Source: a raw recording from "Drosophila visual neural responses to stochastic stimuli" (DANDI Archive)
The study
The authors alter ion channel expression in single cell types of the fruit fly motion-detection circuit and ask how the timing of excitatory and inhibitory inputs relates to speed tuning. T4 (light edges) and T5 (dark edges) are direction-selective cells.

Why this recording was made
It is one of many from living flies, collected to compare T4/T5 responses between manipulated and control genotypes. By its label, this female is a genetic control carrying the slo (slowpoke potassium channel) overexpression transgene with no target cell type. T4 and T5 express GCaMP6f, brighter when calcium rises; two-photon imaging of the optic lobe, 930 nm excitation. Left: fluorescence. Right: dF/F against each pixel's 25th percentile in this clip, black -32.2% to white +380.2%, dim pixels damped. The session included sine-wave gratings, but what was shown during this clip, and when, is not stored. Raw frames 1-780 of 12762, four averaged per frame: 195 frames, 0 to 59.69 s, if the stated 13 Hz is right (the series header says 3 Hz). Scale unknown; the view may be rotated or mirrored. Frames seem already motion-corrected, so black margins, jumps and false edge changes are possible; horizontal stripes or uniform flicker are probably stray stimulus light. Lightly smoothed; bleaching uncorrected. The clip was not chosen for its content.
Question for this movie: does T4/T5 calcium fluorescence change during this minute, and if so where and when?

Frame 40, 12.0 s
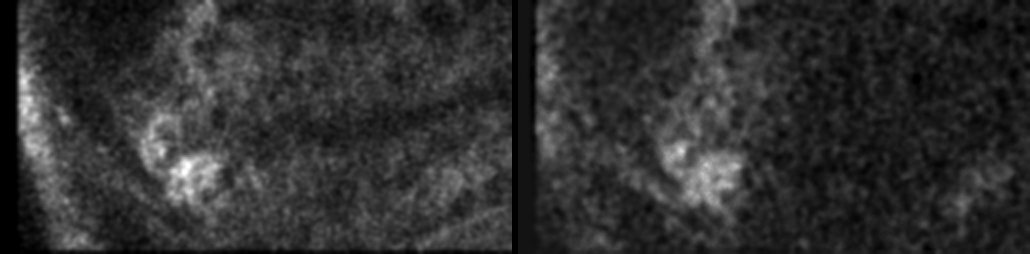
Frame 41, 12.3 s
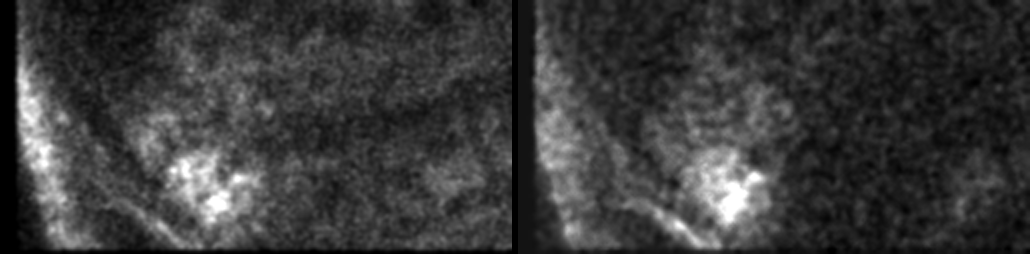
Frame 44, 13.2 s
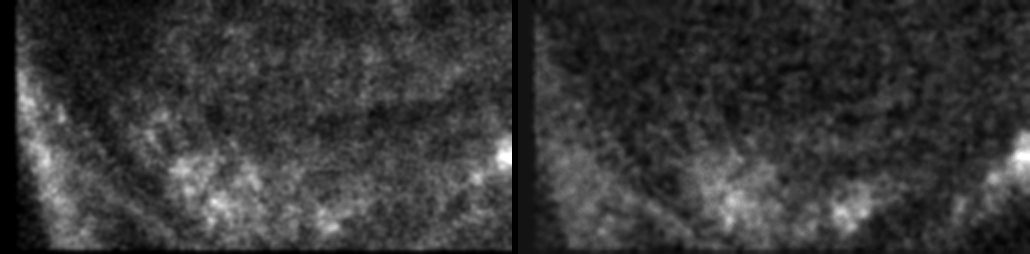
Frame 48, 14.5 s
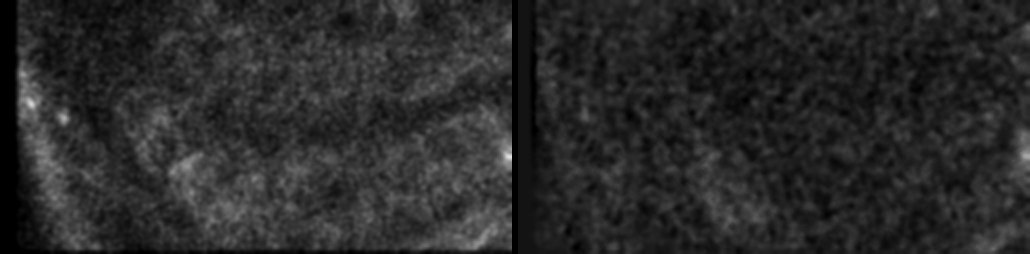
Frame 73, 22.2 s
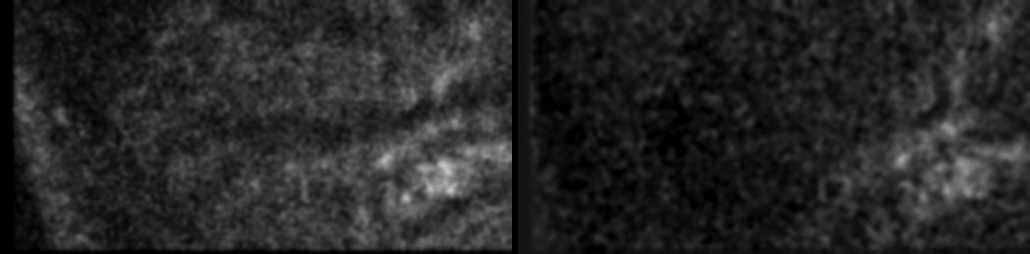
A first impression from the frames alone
Far-end arbors start responding about every 12 s, roughly twice per background-light cycle. Seen: new far-end activity begins near 8.9, 21.5, 32.9, 45.2 and 57.5 s, at intervals of about 11.4 to 12.6 s on the 13 Hz time base. The background alternately rises (from about 9, 32 and 57 s) and falls (from about 20 and 45 s), so a full cycle takes about 24 s. The arbors beside the strip do not follow this rhythm: they are mostly raised in the darker phases and quiet late in the bright ones. Inference: the far end may respond at both brightening and dimming, as a mixed T4 (light edge) and T5 (dark edge) population would, and the rhythm may reveal the missing stimulus schedule. The extra event at 36.6 s does not fit, and five onsets are few.

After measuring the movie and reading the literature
Fly motion cells answer each slow light change
Motion-detecting neurons in a fly's brain became active around each of five slow brightenings or dimmings of stray light in one minute, and other flies did so at the same clock times, so the rhythm most likely comes from the screen, although what it showed is not recorded.

T4 and T5 cells report moving light and dark edges, and their terminals form a map of visual space. The first reader saw the far end of both bands respond about every 12 s, twice per cycle of a slow background light.

What speaks against it comes first. Far-end onsets alone are not significantly locked to background change (p 0.19) or to other flies' onset times (p 0.10). Seven far-end onsets are detected, and the supposed exception at 36.6 s is among the most robust. A 12 s interval appears only if two of the seven are set aside.

What holds is that the five listed onsets exist and each is near the start of a background rise or fall. Across the whole field the pattern is strong: 62 to 297 block onsets at each of five transitions, and 0 to 2 in each of five quiet intervals. It is not stray light, since responses are several times larger, occur when background falls, and are shaped like neurites.

The claimed contrast with the arbors beside the strip is wrong. They begin at 11.7, 24.0, 33.9 and 46.5 s, 1 to 3 s after the far end in four of five transitions, and decay slowly. Together with the middle they are the better locked part.

Onset timing is shared among five usable flies of four labels, including the three genetic controls alone. So the population rhythm belongs to a shared stimulus schedule, not to one fly or genotype. Brightness ramps last 4-6 s, and activity travels strongly along the bands in 13 of 25 fly-transitions. Moving edges would give both, but this is inference; travel is clear in two of five transitions in the main movie and absent in one fly.

The reader's T4-plus-T5 idea is plausible and untested. In four of five flies the pattern for a brightening resembles that for the following dimming more than that for the next brightening, as expected if both sweeps share a direction and terminals are grouped by direction. Blocks mix terminals, so cell type cannot be assigned.

The source paper could not be opened. The nearest paper that was opened starts T4/T5 recordings with ON and OFF edges in four directions. What is left as new is an approximate schedule for this minute, not a biological result. Frame averaging and excerpting could not create the delays, but they leave only five transitions to judge.

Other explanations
1. Whole-field steps or flicker. For: responses to both rises and falls. Against: ramps of 4-6 s, and strong travel in 13 of 25 fly-transitions; the other 12 do not count against it. About 13%.

2. Moving gratings or another pattern with a separate background change. For: the session label names sine-wave gratings. Against: almost no onsets in quiet intervals in the main movie (0-2 blocks each), though fluorescence stays raised near the strip at 28-32 s. About 12%.

3. Spontaneous rhythm. For: the far end alone is not significantly synchronous with other flies (p 0.10). Against for the population: 0 of 5000 shuffles. About 2% for the population; up to 10% as a contributor to individual far-end events such as 36.6 s.

4. Stray light alone. For: rises begin together at 8.9, 32.9, 57.5 s. Against: far end also rises when background falls, in neurite shapes, several times larger. About 1%.

5. Motion or registration. For: left margin shifts near 45 and 57 s; the image is offset by 2.2-2.4 px at 8.9, 12.0 and 45.8 s. Against: SD only 0.6-0.8 px in the 2x image; bright patches with unchanged neighbours. About 2%.

6. Single terminals answering both polarities. For: 93 of 226 far-end blocks responded to a rise and a fall, 83 expected if independent. Against: blocks hold several terminals. Cannot be separated here.

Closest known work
PMC13211874 (opened at passages): nearest. T4/T5 recordings 'always started' with ON and OFF edges moving in four directions at 20 deg/s, to select terminals. Same: session start, both polarities, T4/T5 calcium imaging. Differs: another laboratory, known stimulus, no 12 s schedule.

PMC8769539 (opened at passages): GCaMP6f in T4/T5 terminals, ON and OFF edges, retinotopic organisation stated. Differs: stimulus known, tuning measured.

PMC7069908 (opened at passages): review; T4 for brightness increments, T5 for decrements, both in shared layers by direction. Differs: no such recording.

PMC5047565 (opened at passages): regional maps of T4/T5 terminals for grating direction. Differs: no edges or polarity.

PMC5582866 (not opened; abstract): T4 ON, T5 OFF, four subtypes each.

Left as new: only an approximate reconstruction of the first-minute background schedule of these files. No new biology.

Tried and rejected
- Far-end locking: p 0.19 to background change, p 0.10 to four other flies. The circular null is coarse because the stimulus is nearly periodic and there are only five transitions.
- The 36-39 s cluster: my first version said four other flies show it. Recounted: 38 block onsets in the main movie, 14 in rec_15983037, 15 in rec_15982361, 2 in rec_15982185, 0 in rec_15982833. So 2 of 4 usable flies, and modestly; 195 in rec_15982697 are unreliable because of frame shifts.
- My first version said activity travels at each transition and that three other flies had different genotypes. Corrected: clear far-to-near travel in 2 of 5 transitions; five usable flies carry four labels.
- Wave direction at rise 1 and fall 1 differs between flies, and rec_15982361 shows no strong travel.
- Rise/next-fall map similarity fails in rec_15982361 (0.05, against 0.32 for same polarity).
- Background course correlates only 0.32-0.82 between dark regions of the five flies; several of these regions contain neural light.
- rec_15983037 has a brief drop that creates a false onset cluster at about 6.5 s (106 onsets in a quiet interval); it was kept in.
- First motion script failed, rerun.

Processing: averaging four frames limits timing to 0.31 s and cannot create 1-3 s delays. Each pixel's 25th-percentile baseline affects amplitude, not onset order, but may weaken near-strip amplitudes because that area stays bright for long. 90-580 left-panel pixels are clipped in the bright frames checked, so peaks are lower bounds. The single plane mixes overlapping terminals. The 60 s excerpt gives only five transitions, too few to establish a period.

